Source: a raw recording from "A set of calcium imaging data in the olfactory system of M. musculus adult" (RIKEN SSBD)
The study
In vivo two-photon GCaMP imaging in adult mice of sensory neuron cell bodies, their axon terminals in glomeruli, and mitral/tufted cell dendrites and cell bodies. The experiments compare activity during nasal airflow and during odors at several dilutions.

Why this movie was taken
It is one recording of many, labelled amyl acetate 1:2000 (inferred from 'aa2000'); a companion recording from the series uses increased nasal airflow instead. The field is in olfactory bulb glomeruli, and the signal is inferred to come from mitral/tufted cell dendrites. GCaMP (variant not recorded) brightens when calcium rises. Artificial sniffing, one cycle per 0.6 s, is also inferred. Both panels show the same 509 x 24 µm strip, 0.66 µm per pixel before 3x enlargement. Top: gray fluorescence, fixed contrast. Bottom: dF/F against the mean of 36-41 s, blurred: black no change, red +30%, yellow +80%, white +150% or more, blue -25%, cyan -50%. Frames are 0.106 s apart, each the mean of 3 scans, covering 36.0-63.9 s of a 70 s recording. Stimulus times were not recorded; onset near 43 s is inferred from sampled trials of the series, and the end is unknown. There is no motion or bleaching correction, and detector offset was not subtracted. The recording may be uneventful.

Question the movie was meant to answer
Does fluorescence in this strip change around the odor period, and if so where, when and in which direction?

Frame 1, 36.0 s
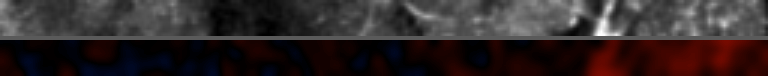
The strip crosses olfactory bulb glomeruli, where olfactory sensory axons expressing one receptor type converge and excite the apical tufts of mitral and tufted cells. The GCaMP signal, inferred to come from those tufts, reports calcium entering through glutamate receptors and voltage-gated channels as the dendrites depolarise. Periglomerular and short-axon cells restrain both the axon terminals and the tufts, so an odor can raise calcium in one glomerulus and lower it in another. Airflow alone can also drive this circuit: in other work, sensory axons responded to airflow in about half of glomeruli and mitral dendrites in about 80% [reviewed in PMC13116878]. The experiment asks which tufts dilute amyl acetate recruits or suppresses on top of that sniff-driven rhythm.

Before the expected odor, the tufts are already unevenly active. Mottled neuropil, probably glomerular tufts, is broken by a dark gap, perhaps a vessel or a space between glomeruli, and by brighter processes that look like dendrites. The thick oblique process and the granular neuropil beyond it sit roughly 10% above their own 36-41 s mean, while the rest stays near baseline. That region is probably in a spontaneous or sniff-coupled calcium rise, shared across its dendrites; a slight focus shift could mimic it, and one frame cannot separate these.

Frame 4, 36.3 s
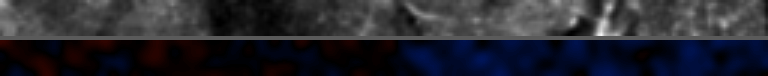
The tufts around and beyond the thick oblique process lose their calcium rise within about 0.3 s. They hold at roughly 10% above baseline through 36.1 s, weaken by 36.2 s and end about 4% below their mean. The neighbouring neuropil, between the curved process and the oblique one, dips slightly earlier and by a similar small amount, while the tufts at the far end beyond the dark gap rise about 5% at 36.1-36.2 s and then settle. Separate territories are therefore out of step, as expected if glomeruli receive input with different strengths and latencies.

A fall lasting half of the inferred 0.6 s cycle fits sniff-coupled drive: sensory input wanes, periglomerular inhibition probably helps repolarise the tufts, and pumps and buffers clear calcium. The processes keep their shape and place, making a large focus shift less likely, though slight axial movement could contribute. Only a repeat in later cycles would establish a rhythm. No odor is expected yet, so this swing is background against which any response must be judged.

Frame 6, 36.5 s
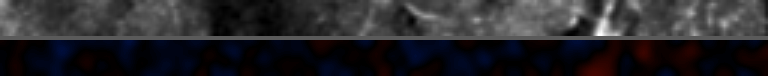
The tufts around and beyond the thick oblique process refill with calcium after reaching their low point. At 36.4 s they sit lowest, about 7% below their mean. About 0.1 s later the granular neuropil is back near baseline, and the oblique process is already slightly above it. High at 36.0-36.1 s, low at 36.4 s and recovering at 36.5 s, these dendrites trace most of one cycle close to the inferred 0.6 s sniff. This strengthens the sniff-coupled reading, probably renewed glutamate release from airflow-driven axons, though one cycle does not prove a rhythm.

The far-end tufts beyond the dark gap are only now settling, from weakly raised to about baseline, so they may lag, although a change of 1-2% is near the noise. The rebound is shared by process and neuropil, so small tissue movement could also contribute. It still precedes the expected odor.

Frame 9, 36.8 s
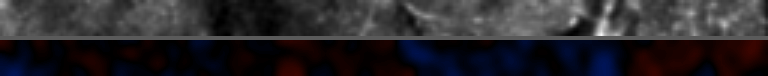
The tufts in the granular neuropil beyond the thick oblique process complete a second calcium rise, about 0.6 s after the first. They climb from near baseline at 36.5 s to about 10% above it at 36.6 s, stay near 8% at 36.7 s and fade by 36.8 s. The neuropil between the curved and oblique processes dips by about 2% from 36.7 s, again starting to fall before the granular neuropil, as it did a cycle earlier. This repeat, with the same offset, strengthens the case for sniff-coupled drive: airflow probably excites these glomerular territories at slightly different phases, and inhibition of one by the other is possible but not needed. Two cycles are still few, and tissue movement at the same rhythm could contribute.

The oblique process drops sooner than the neuropil, reaching baseline at 36.7 s and going below it at 36.8 s, so it may belong to different dendrites or be more sensitive to small shifts. The tufts beyond the dark gap flicker by only about 1%, too little to time here. No odor is expected yet.

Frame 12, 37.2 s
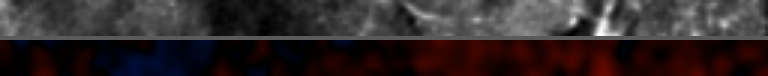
The tufts along and beyond the thick oblique process go through another trough and begin a third rise, again about 0.6 s after the last. The granular neuropil falls about 4% below its mean by 37.0 s, stays low at 37.1 s and is about 4% above it and rising at 37.2 s. Three rises at this spacing make sniff-locked drive the likeliest source of the rhythm, probably bursts of glutamate from airflow-sensitive axons. In a companion recording of this field, an increase in airflow drives the same neuropil strongly, which supports that reading.

The neuropil between the curved and oblique processes recovers first: near baseline at 37.0 s, about 3% up at 37.1 s and 6% up when its neighbour joins at 37.2 s. It leads by about 0.1 s, perhaps through earlier or stronger input.

The oblique process swings from about 6% below to 8% above its mean in one 0.1 s step. It brightens across its whole width with little sideways shift, so calcium is the simpler cause, though axial movement could add. The far-end tufts do not clearly join the rise yet. No odor is expected yet.

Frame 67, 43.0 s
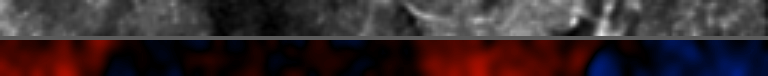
Two groups of tufts abruptly gain calcium at 43.0 s, the first candidate odor response. Between the curved and oblique processes, the neuropil goes from slightly low at 42.9 s to about 11% above its mean one step later, roughly twice its recent sniff-linked peaks. The tufts at the far end beyond the dark gap, which had only rippled by a few percent, reach a similar level in the same step, while the tufts nearer the gap stay near baseline. Such borders suggest separate glomeruli, probably receiving fresh glutamate from axons whose receptors bind amyl acetate.

The oblique process and granular neuropil beyond it fall to about 5% below their mean. Their lows near 41.8, 42.4 and 43.0 s keep the 0.6 s rhythm, and this one is no deeper than many earlier troughs, so it needs no lateral inhibition. Opposite changes in neighbours argue against uniform dimming, though local movement remains possible. The onset matches the inferred odor time; persistence must confirm it.

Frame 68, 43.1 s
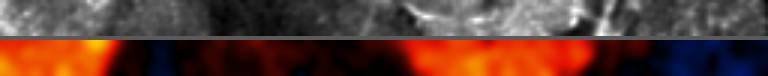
The two recruited glomerular territories load calcium steeply, strengthening the odor-response reading. The far-end tufts climb to about 47% above their mean and the neuropil between the curved and oblique processes to about 40%, some seven times or more its earlier sniff-linked peaks. From about 10% at 43.0 s, both signals have roughly quadrupled in 0.1 s. Fine processes within the neuropil brighten in place, so movement is an unlikely cause. Glutamate from amyl acetate-sensitive axons is probably depolarising these tufts. External tufted cells may amplify it: in bulb slices they are readily excited by sensory axons and pass that excitation to mitral cells [PMC6709216].

The response stops sharply at the curved process and before the tufts nearest the dark gap, as expected if neighbouring glomeruli carry different receptors. The oblique process returns to slightly above baseline, while the granular neuropil beyond it stays about 4% low. That still fits its usual trough, so lateral inhibition remains unproven.

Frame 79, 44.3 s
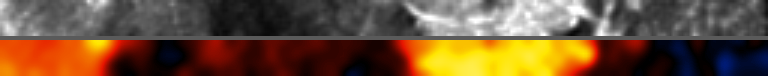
The odor response persists through two more inferred sniffs, and the two recruited glomerular territories diverge. The far-end tufts load fastest, peaking at about 87% above their mean at 43.4 s, reaching only 81% at 43.9 s and falling to 46% by 44.3 s. The neuropil between the curved and oblique processes peaks at about 54% at 43.2 s, sags to 32% at 43.5 s, climbs to nearly 70% at 43.8-43.9 s and is near 78% by 44.3 s. Part of the contrast at 44.3 s is sniff phase, but the peaks themselves fall in one territory and grow in the other. Other work found both adapting and facilitating glutamate input over successive inhalations [PMC8059884]; the first territory probably adapts, while the second gains drive or accumulates calcium.

A small spot just beyond the oblique process rises to about 50% at 43.4-43.5 s and falls to about 20% by 44.3 s, perhaps a separate tuft or dendrite.

The granular neuropil misses its next rise, dropping to about 10% below its mean at 43.6 s, returns only to baseline at 43.9 s and dips again at 44.2 s. Its previous peaks were 7-11%. Lateral inhibition or a loss of glutamate input could explain this; weaker airflow or local focus drift could too.

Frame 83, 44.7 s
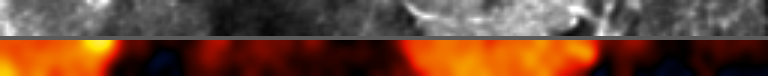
The two recruited glomerular territories stay active but still rise and fall with the inferred sniff. The neuropil between the curved and oblique processes crests at about 84% above its mean at 44.4 s, its highest peak so far, then loses calcium to about 50% by 44.7 s. The far-end tufts refill from about 46% to 65% at 44.5 s, a lower peak than their last, and sag to about 50%. Each territory refills about 0.1 s apart, so they share the sniff but at different phases, and one still builds while the other wanes. Pulses of glutamate, partly cleared between sniffs, would explain this raised, rippling calcium.

The granular neuropil climbs from about 8% below its mean at 44.2 s to 10% above it at 44.5 s, then returns toward baseline. That peak matches its larger sniff-linked rises before odor, so its drive has recovered after two weak sniffs and any suppression was brief so far. The small spot beyond the oblique process brightens again to about 30% at 44.4-44.5 s, suggesting that it too follows the sniff.

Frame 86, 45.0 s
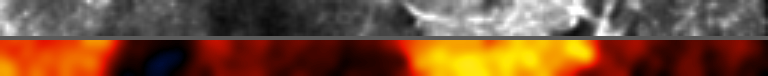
The recruited tufts between the curved and oblique processes take on another pulse of calcium, probably glutamate from the next inferred sniff of amyl acetate. They hold near 50% above their mean through 44.8 s, jump to about 67% at 44.9 s and reach 70% at 45.0 s, about 0.6 s after their last high. That high was about 84%, so this territory, which had been building, has begun to give back part of its response.

The far-end tufts bottom out near 40% at 44.8-44.9 s and only begin recovering at 45.0 s, again trailing by about 0.1 s. Their lows and highs have both drifted down since 43.9 s; receptor adaptation, weaker release or growing periglomerular inhibition could contribute.

The granular neuropil dips about 3% below its mean at 44.8 s and returns to 9% above it by 45.0 s, so its airflow-like rhythm persists at about its pre-odor size during the response.

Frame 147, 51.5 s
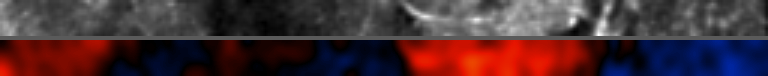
The two recruited glomerular territories have lost more than half of their odor-linked calcium and then settled at a lower, steady rhythm. The neuropil between the curved and oblique processes now cycles between about 12% and 31% above its mean, against 50-70% near 45 s; the far-end tufts cycle between about 15% and 31%, still trailing by about 0.1 s. Most of the loss came within 4-5 s of onset, and the sniff peaks have held near 30-35% since about 48.5 s. Such regular refilling suggests that amyl acetate is still arriving and that the tufts have adapted to it. In other work, habituation after longer odor exposure was traced to the sensory neurons rather than to exhausted glutamate release [PMC4585128]; periglomerular inhibition could add here.

The granular neuropil keeps its sniff rhythm but peaks only near baseline and falls to about 10% below it, averaging some 4-5% low since about 45.4 s. This shift of the whole cycle fits mild lateral inhibition, reduced glutamate input or weakened airflow drive. The tufts nearest the dark gap stay within about 2% of baseline, so uniform bleaching explains little of it, though local focus drift could.

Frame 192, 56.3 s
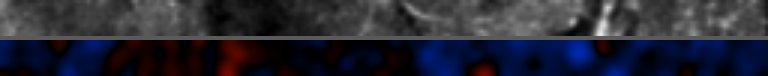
The two recruited glomerular territories lose their remaining odor-linked calcium, and sniffs no longer refill them. The neuropil between the curved and oblique processes goes first: it misses its refill, is only about 9% up at 55.1 s, crosses baseline near 55.4 s and settles about 6% below it. The far-end tufts take one last, cut-short refill to about 25% at 55.1 s, then drop to near baseline by 55.8 s and slightly below it by 56.3 s. Since calcium clears within about 0.7 s, slow clearance cannot have sustained the plateau seen at 51.5 s. Continuing odor input is likelier, probably ending near 55 s. The undershoot may reflect adapted receptors or lingering inhibition, though focus drift or bleaching could add to it.

The granular neuropil still cycles, low at 55.5 s, about 8% above its mean at 55.8-55.9 s and low again at 56.1-56.2 s, so sniffing apparently continues. It had already reached about 5% at 55.3 s, so the slightly larger peak after the odor response is only weak evidence for release from lateral inhibition.

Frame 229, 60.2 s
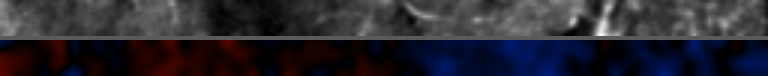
The two recruited glomerular territories remain free of odor-driven calcium, but their aftermaths differ. The far-end tufts, slightly low at 56.3 s, hover within about 3% of baseline. The neuropil between the curved and oblique processes stays roughly 5-10% below its mean, and its sniff-linked ripple, still present, is about half its pre-odor size. This deficit has lasted more than 4 s, so its axons may be adapted or releasing less glutamate, perhaps with lingering periglomerular inhibition. Recovery elsewhere argues against uniform bleaching, but slow tilt or focus drift remains possible, since the dark gap and nearby tufts are slightly raised, and the same territory wanders upward by a similar amount late in a companion airflow recording.

The granular neuropil still cycles: it peaks about 7% above its mean near 58.8 s and 9% at 59.4-59.5 s, matching its pre-odor height, and is low by 59.7-59.8 s. Its next rise, near 60.0 s, barely reaches baseline. Airflow drive therefore persists but varies between sniffs, so peak height is weak evidence for lateral inhibition or its release.

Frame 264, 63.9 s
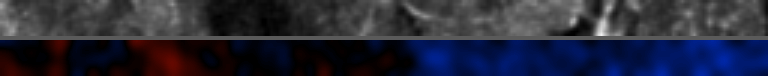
The circuit ends the record under sniff-linked drive alone, with no new odor response. The granular neuropil gains calcium to about 5% above its mean at 62.9-63.1 s, drops to about 8% below it by 63.4 s, comes only within 2% of baseline at 63.6 s and falls to about 11% below by 63.9 s. Airflow-driven glutamate release probably continues, with uneven strength between sniffs. These lows equal those during the odor, so a dip of this size does not require odor.

The neuropil between the curved and oblique processes returns to about 1% below baseline at 63.0 s and again at 63.5-63.6 s, then sinks to about 8% below by 63.9 s. These small, slightly leading rises are a little smaller than before odor, and their whole level is creeping back toward baseline, as expected if adaptation or lingering inhibition is fading, or if slow drift is reversing.

The far-end tufts stay within about 4% of baseline, while those nearest the dark gap are up to 5% raised and a thin process beyond them 5-12%. That lasting rise, without strong pulses, could be tonic calcium or slow focus drift, so the opposite deficit is not secure evidence of inhibition.

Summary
Olfactory sensory axons release glutamate onto mitral and tufted dendrites in glomeruli, and GCaMP reports the resulting calcium. From 36 to 43 s, the granular neuropil beyond the oblique process rose 3-11% above its mean every 0.60 s, probably driven by airflow, and the neuropil between the curved and oblique processes rippled about 0.1 s ahead. At 43.0-43.1 s this second territory and the far-end tufts loaded calcium abruptly, consistent with amyl acetate binding their receptors. The far-end tufts peaked first, at about 87% at 43.4 s, and declined; the second territory built over three sniffs to about 84% at 44.4 s. The tufts nearest the dark gap stayed near baseline. Sniff-paced ripples rode on the raised level. Within about 5 s both weakened, probably through receptor adaptation and perhaps periglomerular inhibition, to a plateau cycling between roughly 12% and 35% that lasted to about 55 s. Both then fell to or below baseline within a second, with no return by 63.9 s. The granular neuropil missed one rise at onset, recovered, then averaged about 4-5% low from 45.4 to 51.4 s, and kept cycling throughout.

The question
Yes: fluorescence changes, clearly for the increases and only weakly for the decrease. Two territories brighten together from 43.0 s: the far-end tufts and the neuropil between the curved and oblique processes. They are strongest at 43.4-44.4 s, steady at a lower level from about 48.5 s, and lost at the end: the second territory after its last refill at 54.6 s, the far-end tufts after a cut-short one at 55.1 s. The granular neuropil dips about 10% below its mean at 43.6 s and sits slightly low later, but it reaches the same lows near 60-64 s without odor, so inhibition is uncertain. Because valve times are missing, attributing the rise to amyl acetate rests on timing, borders, persistence and contrast with the companion airflow recording of the same field, where the far-end tufts barely change and the second territory rises at most about 17%.

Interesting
1. Airflow and odor recruit largely different glomeruli. The granular neuropil, not excited by amyl acetate, rises to about 55% in the companion airflow recording, and so to a lesser degree (about 34%) do the tufts between the dark gap and the curved process; the far-end tufts do the reverse. This separation is secure for these two trials. Whether odor also inhibits the granular neuropil is a guess: strong lateral inhibition is scarce in other work [PMC6367436], and suppressed mitral/tufted calcium nearly always accompanies reduced glutamate input [PMC8059884]. Test with odor-free trials, glutamate imaging and local GABA-receptor block.

2. The two territories changed in opposite ways over the first sniffs, one adapting at once, the other growing and then adapting, before both held a similar plateau. Adapting and facilitating glutamate inputs have both been seen over successive inhalations [PMC8059884]. The peak heights are clear; the site is unknown. Test by imaging axon terminals and tufts together while varying odor duration and sniff rate.

3. The second territory led the far-end tufts by about 0.13-0.19 s in the sniff rhythm before, during and after the odor, and also in the airflow recording. The order therefore probably reflects each glomerulus's place in the airflow or its receptor, not amyl acetate alone. Confidence is moderate, because the far-end ripple before odor is only about 2%. After odor, only the second territory stayed 5-10% low around 56-60 s; adaptation, inhibition or drift could each explain that. Test with faster, sniff-locked repeats and a structural reference marker.

